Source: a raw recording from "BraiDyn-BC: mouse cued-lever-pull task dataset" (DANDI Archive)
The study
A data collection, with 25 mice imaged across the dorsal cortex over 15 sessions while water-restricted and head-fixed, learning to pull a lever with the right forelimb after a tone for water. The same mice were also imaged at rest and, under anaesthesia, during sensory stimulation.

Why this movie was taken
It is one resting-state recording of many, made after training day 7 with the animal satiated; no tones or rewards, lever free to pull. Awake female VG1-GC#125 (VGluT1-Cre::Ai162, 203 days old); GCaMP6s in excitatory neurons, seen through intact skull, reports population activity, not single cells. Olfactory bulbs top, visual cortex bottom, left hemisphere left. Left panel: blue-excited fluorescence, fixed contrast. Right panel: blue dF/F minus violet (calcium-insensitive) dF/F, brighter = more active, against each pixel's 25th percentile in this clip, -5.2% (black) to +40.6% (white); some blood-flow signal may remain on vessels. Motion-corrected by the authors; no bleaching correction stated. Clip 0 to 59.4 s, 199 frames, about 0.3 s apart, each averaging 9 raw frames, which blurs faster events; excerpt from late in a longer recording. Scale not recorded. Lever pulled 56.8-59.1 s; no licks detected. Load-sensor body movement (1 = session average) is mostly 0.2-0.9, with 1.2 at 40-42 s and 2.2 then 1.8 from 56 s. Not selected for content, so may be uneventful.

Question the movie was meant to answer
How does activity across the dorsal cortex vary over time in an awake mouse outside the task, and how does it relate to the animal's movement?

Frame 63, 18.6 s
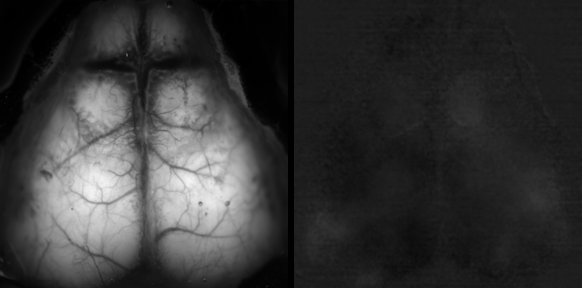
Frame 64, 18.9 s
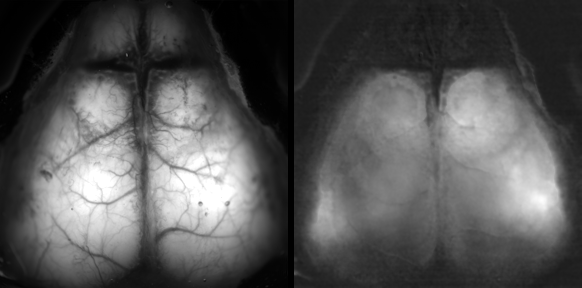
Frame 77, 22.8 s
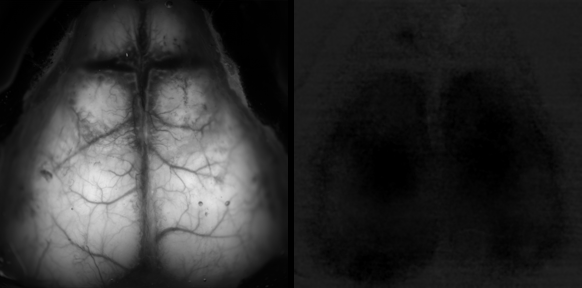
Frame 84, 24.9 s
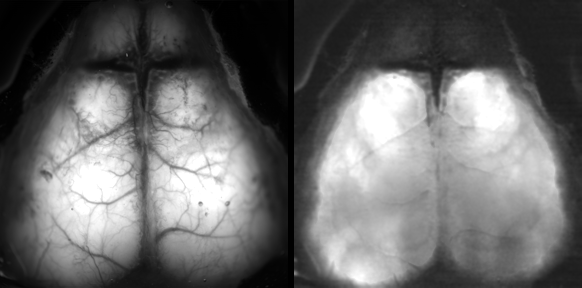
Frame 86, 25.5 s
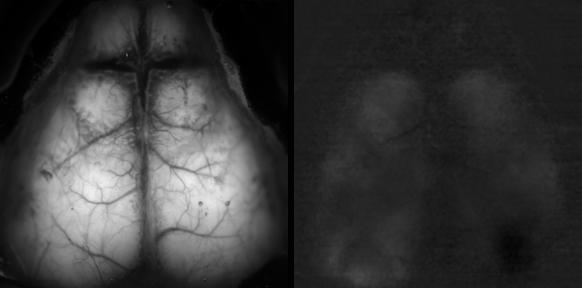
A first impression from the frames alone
A one-sided lateral plus frontal pair lights up just before several bilateral bursts. Seen: the same motif, one lateral patch with one frontal patch in the same hemisphere, appears at 32.7 s (left; burst at 33.0 s), at 35.4 s (left, nearly the same two patches; burst at 35.7 s), during 20.7-21.3 s (left; burst at 21.9 s) and faintly at 18.6 s (right; right-weighted burst at 18.9 s). Known: mouse whisker somatosensory and frontal motor areas are strongly and reciprocally linked within a hemisphere. Inference: spontaneous or whisk-driven activity in a sensory-motor loop may act as an ignition site that callosal and thalamic loops then spread. The hot spot of the following burst matches the pair at 18.9 and 21.9 s but not at 33.0 s, so the pair might permit a burst without fixing its map. It could also reflect one whisker movement that precedes both.

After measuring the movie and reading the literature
One-sided sensory-motor pair is not a burst trigger
Two spots on the left side of a resting mouse's cortex lit up together just before 2 of 17 cortex-wide bursts, but most bursts came without such a pair and most such pairs came without a burst, so this looks like ordinary one-sided sensory-motor co-activity rather than a trigger.

The test this claim most needs came out against it, and two others could not be run. When the two frames that defined the motif are left out, one-sided pairs do not precede bursts more than chance predicts: 2 of 6 epochs in this movie (p=0.33) and 5 of 23 over six movies (p=0.64) within two frames. Raw 30 Hz timing and face video were not available, and cause was never testable.

What is seen: the cortex fired 17 brief, nearly global bursts in a minute. Before 2 of them, at 32.7 and 35.4 s, a left lateral patch reached 10.1% and 9.0% while its mirror stood at 2.9% and -0.4%, and a left frontal patch was two to three times its mirror. The difference maps match (r=0.78). Both appear in uncorrected blue fluorescence without motion or repeated frames. The other two examples are weaker: 20.7-21.3 s is broad left activity, and 18.6 s resembles the coming burst (r=0.86).

Averaging nine raw frames could have produced the 18.6 s example and perhaps the 32.7 s one. It is unlikely to explain 35.4 s, where the pair began a frame earlier and differs from the burst (r=0.02). The one-minute excerpt makes a run of two coincidences easy to over-read.

Some numbers favour the first reader. With the defining frames kept, 4 of 8 epochs precede bursts (p=0.050), and the pooled last-frame test gives 7 of 25 (p=0.028); one other movie reached p=0.047 in a template test. None is corrected for multiple tests. And 12 of 16 testable bursts had no pair.

The better account is ordinary one-sided co-fluctuation. Lateral and frontal imbalance rise together in quiet frames in 6 of 6 movies from three mice (r=0.22-0.65). But with local surround removed this is weak or absent in 4 of 6, so it may be partly hemisphere-wide; and same-side coupling clearly exceeds mirror coupling on both sides only in the main movie, and is weak in mouse #66. Left-right bias carries into bursts (r=0.39-0.76), but it also persists between quiet frames (0.63, 0.70 in the two movies measured).

The nearest paper opened, PMC5328594, already links barrel and motor cortex in spontaneous activity. What remains new is a pair before 2 of 17 bursts in one mouse. The source passages retrieved do not mention it, and report no aberrant brief large events, though the bursts resemble those in PMC5604087. Area names are inferred from position. The ten-minute raw recording with face video would decide it.

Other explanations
1) Ignition site (about 5%). For: frames 110 and 119 precede bursts and are not scaled copies of them (r=0.31, 0.02); pooled last-frame test with defining frames p=0.028. Against: held-out tests negative; the burst at frame 120 is symmetric in the patches (-0.2, -0.1). The causal test (silencing) cannot be run.
2) First sub-frames of a focal-onset burst blurred by 9-frame averaging (about 10%). Likely for frame 63 (r=0.86); possible for 110, whose burst stays left-weighted (7.1 and 5.8); unlikely for 119, since the pair is already in 118. Needs raw 30 Hz frames, unavailable here.
3) A whisker or face movement driving both (about 10%). Body sensor is low over 32-36 s (0.3, 0.7), but whiskers are not visible in the clip; needs the face video.
4) Haemodynamic, motion or display artefact (<2%): pair is in blue alone, no motion.
5) GCaMP-line epileptiform events, concerning the bursts, not the pair. Rate and size resemble PMC5604087, but the authors report no signs of such activity. Not settled at 0.3 s.
Pre-burst and burst asymmetry correlate (0.39 main, 0.63-0.76 others), but asymmetry also persists between quiet frames (0.63 main, 0.70 other2, the two measured), so this does not show causal carry-over.

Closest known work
Nearest: PMC5328594 (passages opened). Widefield GCaMP; spikes of barrel cortex neurons are linked to barrel and motor cortex signals in both hemispheres, and to reported axonal projections. Same: spontaneous barrel-motor co-activation. Differs: bilateral averages, no burst precursor. What is left as new: only one-sided pairs before 2 of 17 bursts, not above chance when held out.
PMC6510533 (passages opened): ongoing activity largely bilateral, less so away from the midline, and in M2 during task. Differs: no paired patches or bursts; S1 was among the more bilateral areas.
PMC7835516 (passages opened): isoflurane bursts in rats start at a shifting local focus and usually cross the cortex within 100 ms. Same: focal-onset idea. Differs: anaesthesia, rat, one focus.
PMC5604087 (passages opened): brief, large, nearly always bilaterally symmetric events, about 0.1-0.5 Hz, in some GCaMP6 lines. Same: look and rate of bursts. Differs: no one-sided precursor in the passages read.
PMC6608481 (Vanni and Murphy 2014; not in the open collection; title only, from the source's references): reciprocal connections in somatomotor cortex from spontaneous mesoscale activity.

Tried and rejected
Ring-contrast pair score: pre-burst 0.57 vs 0.29, p=0.015 (lateral alone p=0.043, frontal alone p=0.115), but frames 110 and 119 defined the patches and hold two of the largest scores; no relation to burst side in main (r=0.00), r=0.59 in other2; other-movie p 0.15 to 0.85, with frontal alone p=0.019 in other3, uncorrected. Held-out map template: 0.24 vs 0.27, p=0.67 in main; |r|>0.5 in 4/14 pre-burst vs 20/125 other quiet frames, a raw fraction that leans the other way and was not tested; other2 p=0.047. Frame 104 scored as a right pair by ring contrast but is a bilateral frontal-lateral band by eye, so ring contrast can mislead. Raw 30 Hz frames, videos and silencing were not available.

